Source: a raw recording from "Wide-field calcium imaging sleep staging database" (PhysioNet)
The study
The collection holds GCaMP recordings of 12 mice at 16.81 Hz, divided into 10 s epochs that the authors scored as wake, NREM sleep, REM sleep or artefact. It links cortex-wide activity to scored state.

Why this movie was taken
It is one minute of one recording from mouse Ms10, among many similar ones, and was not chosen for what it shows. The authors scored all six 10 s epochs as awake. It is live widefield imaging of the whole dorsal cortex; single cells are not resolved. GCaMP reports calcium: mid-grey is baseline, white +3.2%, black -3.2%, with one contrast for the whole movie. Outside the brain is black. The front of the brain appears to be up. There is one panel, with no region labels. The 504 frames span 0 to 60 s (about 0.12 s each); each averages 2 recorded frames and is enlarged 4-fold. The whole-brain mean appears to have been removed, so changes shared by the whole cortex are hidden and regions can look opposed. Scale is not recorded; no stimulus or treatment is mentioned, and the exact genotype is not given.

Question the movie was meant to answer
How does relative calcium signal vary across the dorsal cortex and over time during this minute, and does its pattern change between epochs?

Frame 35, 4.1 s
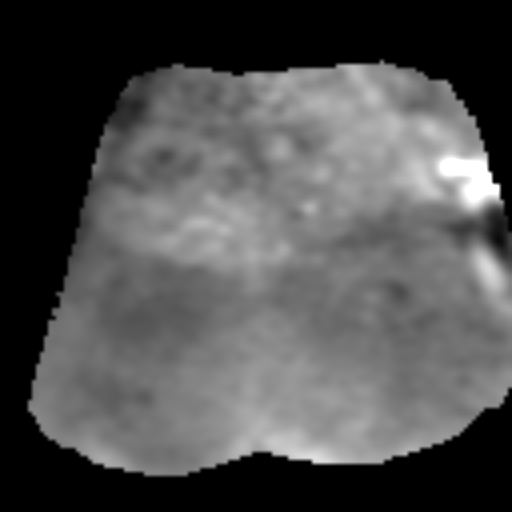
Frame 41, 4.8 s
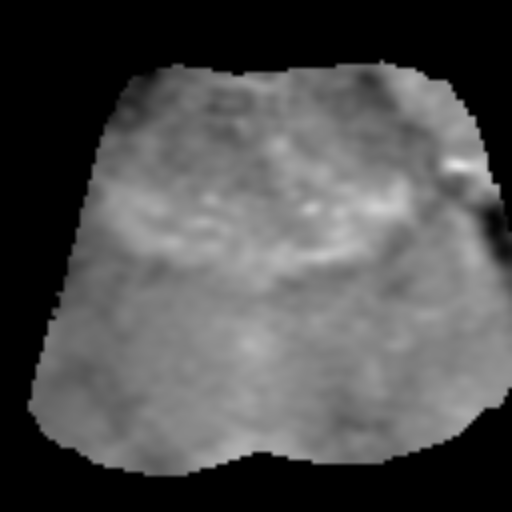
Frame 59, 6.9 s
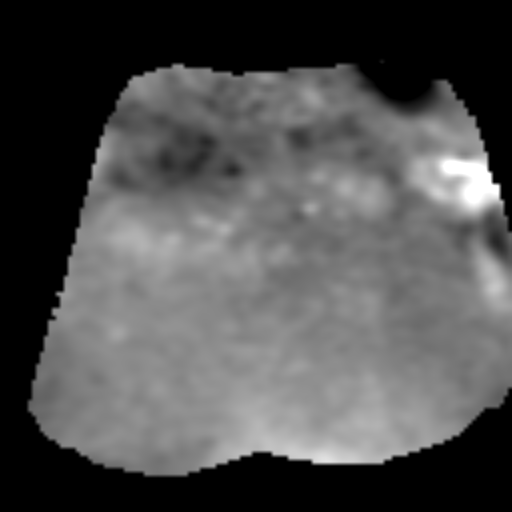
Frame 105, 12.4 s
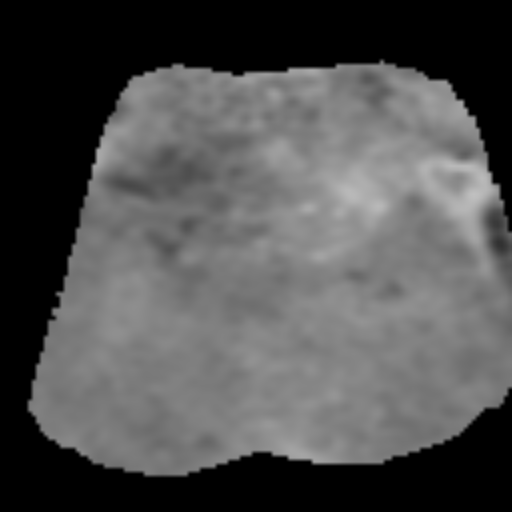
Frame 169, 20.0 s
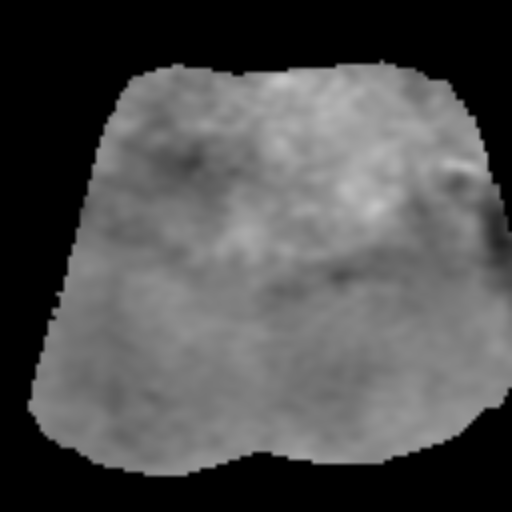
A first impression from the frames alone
The band's sharp U-shaped border and the midline line together resemble the coronal and sagittal skull sutures. Seen: the band ends repeatedly at the same curved border, furthest back at the midline (4.8, 5.1, 31.5, 53.0, 55.3, 58.1 s). The notes record a line along its disturbed-side half that continues back along the midline, dark at 16.2 s and bright at 48.6-48.7 s. Established: the mouse coronal suture bows backward to bregma, where the sagittal suture begins; limb motor and sensory cortex lies nearby. Inference: the 'functional' border may partly be the join between frontal and parietal bones, with motion or tilt changing the signal on its two sides. Motion of a fixed line explains a thin edge more easily than a plateau lasting seconds, so neurons may fill a territory whose outline is optical. The notes suggested a suture or vein for the line but did not apply suture geometry to the whole front-over-back pattern.

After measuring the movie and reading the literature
A fixed curved border splits front from back
In four of four recordings of this mouse, and in neither of two other mice, signal changes differ most across one fixed curved line that resembles a skull join, but no image of the skull was available to say whether bone or brain draws it.

Bone identity, image shift and calcium dependence could not be tested: there is no raw image, registration record or calcium-insensitive channel. The suture reading is therefore inference.

What is seen is firm. In 6 of 6 named frames the frontal band ends within 3 px of one curve in 11-14 of 15 columns. Along that curve the local front-minus-back difference fluctuates most in 4 of 4 Ms10 movies and in 0 of 2 other mice. It exceeds twice the surrounding level in 15 of 24 Ms10 epochs: 11 of 13 wake, 4 of 11 sleep. True opposition is narrower, with negative frame-to-frame correlation in 11 of 24 epochs, all in fc1 and fc6.

Could processing make this? A uniform whole-brain subtraction can create opposition but cannot change a local difference, so it did not create the border. A regression with pixel-specific weights could, and the exact processing is unknown. Averaging two frames can only blur a flash, and the enlargement was undone. This minute was not chosen for the border, but the curve was fitted on it and then applied to the others.

The line is separate. Two of two flashes lose two thirds of their height in one frame, too fast, I infer, for calcium. Only frame 409 carries the front part, on the right (7 of 8 columns; left 0 of 7), centred 1-8 px ahead of the border. The 2.5 s midline brightening need not share its cause.

For an optical or preparation component: one fixed place in one mouse, fine grain mostly in front of it in 3 of 4 Ms10 movies, and grain moving with the step, the last partly circular. The largest step changes favour disturbed frames in fc1, fc6 and fc9 (9, 10 and 7 of 10) but not fc11 (2 of 10).

Against simple motion: one slope sign in the band and no epoch-level link with disturbance. Regression left the step at some frames and removed it at others. Contrast falls in quieter frames in 10 of 12 fc1 and fc6 epochs but does not vanish. Against a passive edge: little gain change in fc11, and a strength that varies between recordings. Against any optical reading: it is stronger in wake, and two other mice cannot exclude individual variation in a functional border.

My reading, about 50%, is a mixture: a front-back signal sharpened by the preparation near the frontal-parietal join, with movement-linked flashes. A purely functional border is the main rival (30%).

No source paper was available. PMC10174627 already places motion-type artefacts on the sagittal and lambda sutures. What may be new is the coronal-like outline, in one mouse.

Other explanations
1. Purely functional border (limb sensorimotor against posterior cortex), about 30%. For: stronger in wake (ratio above 2 in 11 of 13 against 4 of 11 epochs), positive slopes, plateaus of seconds; two other mice cannot exclude individual variation in its place. Against: fine grain stopping at it, unusual sharpness, absence in awake Ms12 (0 of 6 epochs).
2. Purely motion, tilt or bone-plate artefact, about 15%. For: largest changes in disturbed frames in 3 of 4 Ms10 movies; contrast falls in quieter frames in 4 of 6 fc1 and 6 of 6 fc6 epochs; weak frame-level link, r 0.26 and 0.32. Against: uniform slope sign, survival in quieter frames and in 2 of 2 fc6 NREM epochs.
3. Uncorrected blood signal or processing, about 5% for the border; more likely for the 2.5 s midline brightening. Not testable without the haemoglobin channels.

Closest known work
Nearest: PMC10174627 (opened, passages read). Same: in transcranial mouse widefield calcium imaging, non-vascular artefact components, attributed mostly to motion, align with the sagittal and lambda sutures. Differs, and left as possibly new: a coronal-suture-like outline with changes differing across it. That remains unproven as a suture.
PMC12119086 (opened, passages): GFP controls show vessel-linked non-calcium changes, the sagittal sinus suspected near the midline, and brain movement with chewing and licking; no suture-shaped border.
PMC11603678 (opened, passages): alignment to lambda and the anterior suture with global signal regression; context only.
PMC9653484 (opened, passages): sleep imaging through intact skull, calls motion negligible; no such border in the passages.
PMC7647397 (opened, passages): skull scatters strongly.
PMC13012183, PMC8608657: opened, passages; preparation and artefact removal, no match.

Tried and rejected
Quiet high-pass noise map: no border, so no noise difference between bones was shown.
Curl test for image shift: same values as null modes, uninformative.
Regression on anterior texture and edge: R2 0.53 (right) and 0.41 (left), null 95% 0.40 and 0.38; step kept at frames 265 (0.75 to 0.79) and 41 (0.40 to 0.42), reduced at 465 (0.98 to 0.65) and 445 (0.64 to 0.30), nearly lost at 43 (0.39 to 0.11) and 488 (0.54 to 0.03). Texture may carry neural signal, so this is not a clean motion test.
Disturbance terciles: r across the border falls steadily only in fc6 (-0.22, -0.27, -0.40), is not ordered in fc1, and rises in fc11.
Slope maps: partly circular, since the step defines them. They show a softer front-back opposition in all movies. The distant-seed check gives only weak negative values at row 40 in 6 of 6 (-0.10 to -0.34).
Sharpness by distant seed: steep in fc1 and fc6 (0.126, 0.175 per px), but fc9 and fc11 (0.075, 0.066) resemble Ms12 and Ms9 (0.060, 0.065).
Scored sleep state alone: fc6 NREM has the border, fc9 early REM and NREM hardly do.
Corrected from the first draft: fc1 count is 9 of 10, not 8; the border does weaken in quieter frames.

